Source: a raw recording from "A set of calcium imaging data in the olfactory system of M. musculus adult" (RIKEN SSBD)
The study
Two-photon GCaMP imaging in living adult mice at several levels of the olfactory system, comparing activity during nasal airflow (natural breathing, artificial sniffing or continuous flow) and during odors at several dilutions.

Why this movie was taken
It is one trial of a series pairing guaiacol or acetophenone with periodic or continuous airflow. Here the odor is guaiacol 1:1000 with periodic airflow, one artificial sniff per 0.6 s (inferred from labels and signals). The signal is attributed to mitral/tufted cells, probably their dendrites in glomeruli (inferred); GCaMP variant and genotype are not given. Both panels show the same 509 x 24 µm strip, 0.66 µm per pixel. Top: fluorescence, gray, lightly smoothed. Bottom: dF/F against the mean of 47-52 s, 4 µm blur: black no change, red +30%, yellow +80%, white +150% or more, blue -25%, cyan -50%. The 207 frames, 0.106 s apart, each average 3 scans and cover 47.0-68.8 s of a 76 s recording. Odor onset, about 54 s, is inferred from sampled trials, not recorded; offset is unknown. There is no breathing trace and no motion or bleaching correction, and the narrow strip crops structures. The trial was not selected and may be uneventful.

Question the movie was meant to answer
Does fluorescence in different parts of the strip change with the airflow cycle or the odor, and if so when, where and in which direction?

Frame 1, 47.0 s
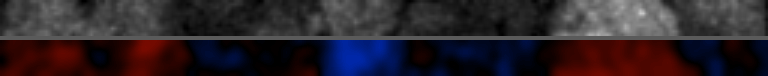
The strip probably crosses several glomeruli of the olfactory bulb, where axons of sensory neurons carrying one receptor type excite the apical dendrites of mitral and tufted cells. GCaMP reports calcium, which enters these dendrites during synaptic drive and spiking. In other work, airflow without odor can drive mitral/tufted cells, because olfactory sensory neurons are also sensitive to air pressure (PMC3027679), while periglomerular and other interneurons shape or suppress the output. Here an artificial sniff every 0.6 s supplies that rhythm, and guaiacol, expected near 54 s, will test which glomeruli add an odor response to it, or lose activity.

No odor is expected yet, but the putative glomeruli are not all at the same calcium level. The brightest, broad dendritic tuft and two dimmer neighbouring tufts at the far end of the strip sit about 10% above their 47-52 s means, while the tuft between them is some 13% below its own. Darker neuropil between the tufts stays near its mean. The tufts' opposite departures suggest they are at different phases of the sniff cycle, though slow drift or motion could contribute. Resting brightness also reflects indicator expression and focus, so the brightest tuft need not be the most active.

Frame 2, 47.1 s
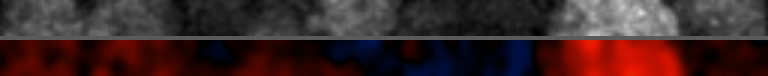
Calcium is rising together in two of the putative glomeruli, as expected if one sniff excites mitral/tufted dendrites in both. Within about 0.1 s the brightest tuft climbs from 10% to about 25% above its pre-odor mean, while the mid-strip tuft, which had been some 13% below, recovers nearly to its mean. The two dimmer tufts at the far end stay slightly raised without climbing further, so the rise is not uniform across the strip.

Airflow-driven sensory input probably opens glutamate receptors and then calcium channels in these dendrites, and GCaMP rises quickly because calcium entry outpaces its clearance. The two tufts move upward together but from very different levels, which fits the mid-strip tuft being only at the start of its own rise while the brightest one nears its peak. The brightest tuft gains across its whole interior, which argues against simple sideways motion, but a focus shift remains possible. Only a repeat every 0.6 s would establish sniff coupling.

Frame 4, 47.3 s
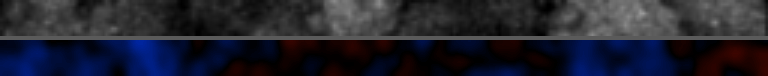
Calcium is falling in the airflow-sensitive tufts as the putative sniff-driven input wanes. The brightest tuft drops from about 25% above its mean through 16% to about 6% below, all within 0.2 s, and the two dimmer tufts at the far end also fall, to 6-10% below their means. Pumps and exchangers probably clear dendritic calcium once glutamate release slackens, perhaps helped by presynaptic inhibition of the sensory axons. Because the reference averages several sniff cycles, dipping below it can simply mark the trough between sniffs and does not show active suppression.

The mid-strip tuft stays near its mean, so a change in overall brightness cannot explain the fall, although local tissue movement might contribute. The tuft beyond the brightest one rises to about 13% as its neighbour begins to fall, then declines, hinting at a later phase. One cycle is too little to confirm that delay or sniff locking.

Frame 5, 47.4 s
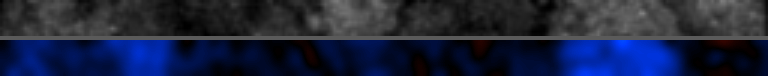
Calcium in the brightest mitral/tufted dendritic tuft keeps draining toward its trough, but the steepest part of the fall is over. The tuft goes from about 6% to almost 20% below its pre-odor mean across nearly its whole width, a smaller step than the one before, completing a swing from about +25% in roughly 0.3 s. That is half of the 0.6 s sniff interval, so the timing suits sniff-driven input that has lapsed, leaving pumps and exchangers to clear calcium, with the loss slowing as less remains to be removed.

The neighbour beyond it loses the rest of its small elevation and is now at its mean, so it still trails by about a frame. The two dimmer tufts at the far end sink a little further, to about 9% and 16% below their means, probably close to their own trough. The mid-strip tuft and surrounding neuropil dip only slightly, so the large fall is local. Tissue movement in time with the airflow could still contribute, and the next sniff should tell whether this tuft rebounds.

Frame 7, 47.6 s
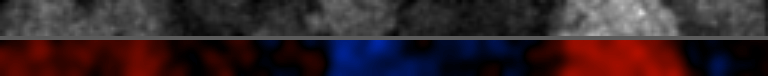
The next putative sniff is refilling the brightest mitral/tufted tuft with calcium, the rebound expected of rhythmic airflow input. The tuft climbs from almost 20% below its mean to just above it, then to about 18% above, within 0.2 s. The two dimmer far-end tufts also rise to about 10% above their means, the outermost one leading by about a frame.

The mid-strip tuft moves the other way, dipping to about 11% below its mean and staying there while the others rise. This closely repeats the pattern at 47.0 s, one sniff interval ago: the tuft is low early in the upswing in both cycles. Its sensory input may arrive later, or interneurons driven by neighbouring glomeruli may briefly suppress it; calcium alone cannot separate these. The tuft beyond the brightest stays near its mean. Two similar cycles favour sniff locking, though airflow-linked movement could also repeat.

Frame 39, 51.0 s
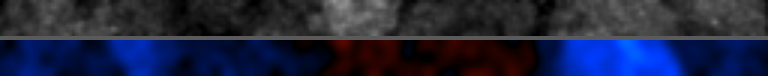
The tufts keep the same sniff-paced rhythm over the next five to six cycles, still before the expected odor, so airflow alone probably sustains it. The brightest mitral/tufted tuft again falls from a little over 20% above its mean to about 24% below. Its troughs at 50.4 and 51.0 s are one sniff apart, with no clear growth or fading of the swing since 47 s.

The glomeruli differ in phase. The two far-end tufts and the brightest one rise almost together, the outermost leading by only a few hundredths of a second, less than a frame. The mid-strip tuft peaks 0.1-0.2 s after them, staying raised while the others drain, and its swing is only about a third as large. The dim neuropil between the mid-strip and brightest tufts rises later still, nearly half a cycle behind, but very weakly. The mid-strip tuft's low level early in each cycle therefore looks like part of a delayed oscillation, perhaps from slower receptor drive or rebound after inhibition, and not necessarily suppression. The order does not follow position along the strip, arguing against a simple spreading wave. Uniform brightness changes cannot explain it either. The tissue moves by less than about 0.1 µm with the sniff, so sideways motion is an unlikely source, though small focus changes could still contribute.

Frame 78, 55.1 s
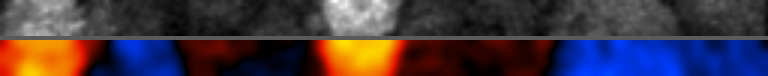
A strong excitatory response, probably to guaiacol, now rides on the airflow rhythm in selected glomeruli. After several more unchanged airflow cycles, calcium jumps between 54.5 and 54.6 s in the mid-strip tuft, the outermost far-end tuft and a dim patch between them, probably another glomerulus that was inconspicuous before. They peak at about +140% or more, a little over +100% and about +95%, then drain within the same sniff. The dim glomerulus is almost back at its mean by 55.1 s, while the other two remain 55-65% above theirs. Odor-bound receptors probably deliver a synchronized glutamate volley, erasing the mid-strip tuft's usual lag.

The broad, formerly brightest tuft loses its airflow peak: it only approaches its mean before falling back to about -21%, and the tuft beyond it likewise skips its peak and sinks to about -14%. The inner far-end tuft still makes a full-sized peak of about +15% on this first odor sniff and drains to its usual trough, although light scattered from its excited neighbour may add to that peak. Interneurons recruited by the excited glomeruli may suppress the quiet ones, but in other work suppressed mitral/tufted calcium nearly always came with reduced glutamate input (PMC8059884), so weaker sensory drive, for instance odor antagonism at receptors, is at least as likely. Such selective, opposite changes argue against tissue movement alone.

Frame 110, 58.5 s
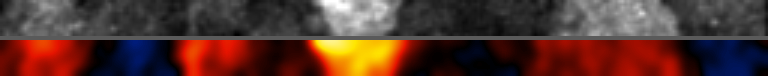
The odor-responsive glomeruli are still pulsing with each sniff, but more weakly and not in parallel. Mid-strip peaks fall from nearly +120% to about +80% by 57.3 s and then hold, whereas the outermost far-end tuft keeps shrinking, from +105% to just under +60%. The dim glomerulus drops from about +63% to +35-45%. Adapting receptors or presynaptic inhibition set differently in each glomerulus would explain this better than a general fading of the odor. All three drain nearly to their means by 58.1-58.2 s, so the tufts as a whole do not accumulate calcium. The exception is a small patch at the mid-strip tuft's edge, which stays about 40% up between pulses after starting lower, probably a process or juxtaglomerular cell that clears calcium slowly; the surrounding tissue shows no matching displacement.

Timing has changed too. From the second odor sniff the outermost tuft tends to peak about a frame before the mid-strip tuft, so the lag erased by the first volley has partly returned. The broad tuft regains a small pulse within about one sniff, reaching only +8 to +12% in most cycles and about +18% at 58.5 s. It now peaks last, 0.1-0.2 s after the inner far-end tuft, whereas under airflow alone the two peaked together. The inner tuft keeps its timing and much of its pulse, but the whole rhythm has dropped, with peaks near the mean and troughs about 17% below. A steady loss of drive or lasting inhibition would fit. The tuft beyond the broad one stays about 10% low with almost no pulse.

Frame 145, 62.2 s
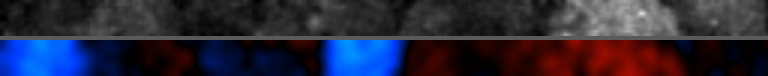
The odor-responsive glomeruli have fallen abruptly from excitation into a post-response depression, while their neighbours have recovered. The pulses continue without much further change until a last volley at 60.1-60.2 s, about +80% in the mid-strip tuft and +40% in the outermost and dim ones. On the next sniff, near 60.8 s, none of the three rises. Calcium in the mid-strip and outermost tufts instead sinks to about 30% below the pre-odor mean by 61.2 s, deeper than their airflow troughs, and stays nearly flat through each following sniff. The dim glomerulus loses its odor pulse too but keeps the small airflow ripple it had before. The slow-clearing patch at the mid-strip edge takes about a second to empty.

Airflow evidently continues, because the neighbours rebound on that very sniff. The broad tuft reaches about +33%, its highest level so far, and then pulses from about +8% to nearly +30%; the inner far-end tuft swings from about -11% to +20%, and both peak almost together again, as before odor. This also argues against bleaching or a failed sniff. Guaiacol has probably ended, given how sharply the pulses stop in all three glomeruli. Strongly driven sensory neurons may be adapted to airflow as well; presynaptic or postsynaptic inhibition could also contribute. The neighbours' immediate recovery fits release from inhibition or removal of an odor that was blocking their receptors, so their suppression was temporary.

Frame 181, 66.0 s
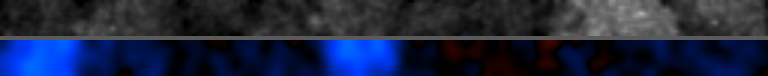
The two glomeruli most strongly excited by guaiacol remain depressed almost 4 s later, while their neighbours keep the airflow rhythm. Calcium in the outermost far-end tuft still sits 25-30% below its pre-odor mean throughout a sniff. The mid-strip tuft is similar but eases from about -34% to -20% by 65.9 s. Small bumps at 64.6 and 65.9 s follow the neighbours' peaks, so its old late pulse may be starting to return, though it is barely larger than the noise.

The inner far-end tuft now swings from about -10% to +20-26%, somewhat more than before odor. The broad tuft's raised level is fading: its peaks slip from about +25% to +18% and its troughs from about +8% to -9%, so its calcium drains below the mean between sniffs once more.

Depression this long and this selective could reflect slow recovery of adapted sensory neurons, which in other work regain much of their response within about 6 s. But repeated odor there reduced mitral/tufted output while sensory input stayed relatively stable (PMC8474650), so a change inside the bulb is an equal candidate. GABA-B inhibition of sensory terminals could add by lowering the gain of their input without shifting its timing (PMC8578712), and intrinsic mitral/tufted changes remain possible.

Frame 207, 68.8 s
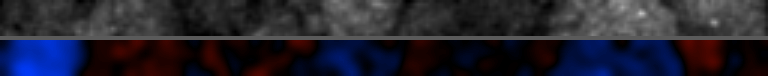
Both depressed glomeruli are regaining an airflow pulse, the mid-strip one further than the outermost far-end one. In each sniff since 66 s the mid-strip tuft rises late, to peaks between about -15% and -5%, with troughs of -20 to -25%. In the last cycle its calcium falls from -12% to -24% by 68.4 s, then climbs to about 5% below its mean at 68.8 s. By then the broad tuft has already dropped from its 68.7 s peak. This restores the lag seen before odor and supports the tentative late pulse noted at 66.0 s. The mid-strip tuft still averages about 15% below its mean, so it is only partly recovered.

The outermost tuft also climbs, its peaks easing from about -21% to -13%, and its ripple has returned to about half its pre-odor size while it stays below its mean throughout. The mid-strip tuft responded more strongly to guaiacol yet has come back at least as far, so recovery does not simply follow response size. Receptor-specific adaptation, or inhibition that differs between glomeruli, may set the pace.

The inner far-end tuft still swings from about -13% to +18-23%, perhaps a rebound from its earlier suppression. The broad tuft's post-odor elevation is gone: over the last five cycles its peaks reach only +8 to +14% and its troughs -15 to -19%, a swing still smaller than before odor.

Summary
Mitral/tufted dendrites in glomeruli probably receive sensory axons of one receptor type each, and local interneurons couple neighbouring glomeruli. Before odor (47-54 s), airflow alone apparently paced calcium every 0.6 s. The broad tuft swung about ±20-25%, the far-end tufts moved almost in step with it, and the mid-strip tuft was weaker and 0.1-0.2 s later.

From about 54.6 s, probably on guaiacol arrival, the mid-strip tuft jumped to +140% or more, joined by the outermost far-end tuft and a dim patch. The broad tuft lost its airflow peak at first and then kept a small, delayed one; the inner far-end tuft peaked normally on the first odor sniff but then ran low until odor ended. Mid-strip pulses weakened to near +80% and held there, while the outermost tuft's kept shrinking. All three glomeruli gave a last pulse at 60.1-60.2 s and none on the next sniff. That abrupt end suggests odor offset, not gradual waning.

Mid-strip and outermost calcium then fell about 30% below the pre-odor mean while their neighbours rebounded at once. By 68.8 s both had regained part of their airflow pulse, and their average level was still about 15% (mid-strip) and 20% (outermost) low.

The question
Largely yes: fluorescence changes with both airflow and odor, differently by region. The airflow swing shows in the broad tuft, high at 47.1 s and low at 47.4 and 51.0 s. In a companion trial of the same strip under continuous airflow, the pre-odor rhythm shrank from about 20% to under 2% in the broad tuft, which ties it to the sniffs. The kymograph shows the mid-strip odor increase, pulsing from about 54.6 to 60.5 s, then a decrease lasting several seconds. The 62.2 s frame shows that decrease alongside raised signal in the broad tuft; at 68.8 s only the outermost tuft remains strongly low, because the mid-strip tuft is then near the top of its returning pulse. A second guaiacol trial repeats this sequence closely.

The answer is partial for cause. Without a breathing trace or recorded valve times, exact sniff phase and odor timing are inferred. Sideways tissue movement with the sniff is below about 0.1 µm, but small focus changes cannot be excluded. Acetophenone drives a different pattern here, strongly exciting the broad and inner tufts, so the response depends on the odor; two odors and one strip cannot establish concentration dependence.

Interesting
1. Strongly excited glomeruli sink below baseline after odor, whereas neighbours do not. The depression follows excitation and not tuft identity: after acetophenone the inner tuft, now excited, falls by about 30% too. It also appears under continuous airflow, so it is more than a lost sniff pulse. Adapted sensory neurons, presynaptic inhibition or changes within the bulb could cause it; in other work mitral/tufted output adapts while sensory input stays relatively stable (PMC8474650). The depression is clear, its cause open. Imaging sensory axon calcium and glutamate release, with and without GABA-B block, would separate these.

2. The neighbours recover on the first sniff without an odor pulse, and the broad tuft overshoots to about +33% before fading over some 5 s; the second guaiacol trial does the same. Release from lateral inhibition is one reading. Loss of excitatory drive is another, since suppressed mitral/tufted calcium elsewhere nearly always came with reduced glutamate (PMC8059884). I am confident of the rebound, unsure of the mechanism. Glutamate imaging in the broad tuft during guaiacol would decide.

3. Guaiacol changes timing as well as size: the mid-strip tuft loses its lag on the first sniff, and from the second sniff the broad tuft peaks last, about 0.15 s behind the inner tuft it used to match. Lateral inhibition could delay it, but slow odor input fits too. Confidence is moderate, since the lags are one or two frames but recur in every cycle. Analysing unaveraged scans with a recorded sniff signal, then silencing periglomerular or short-axon cells, would test this.

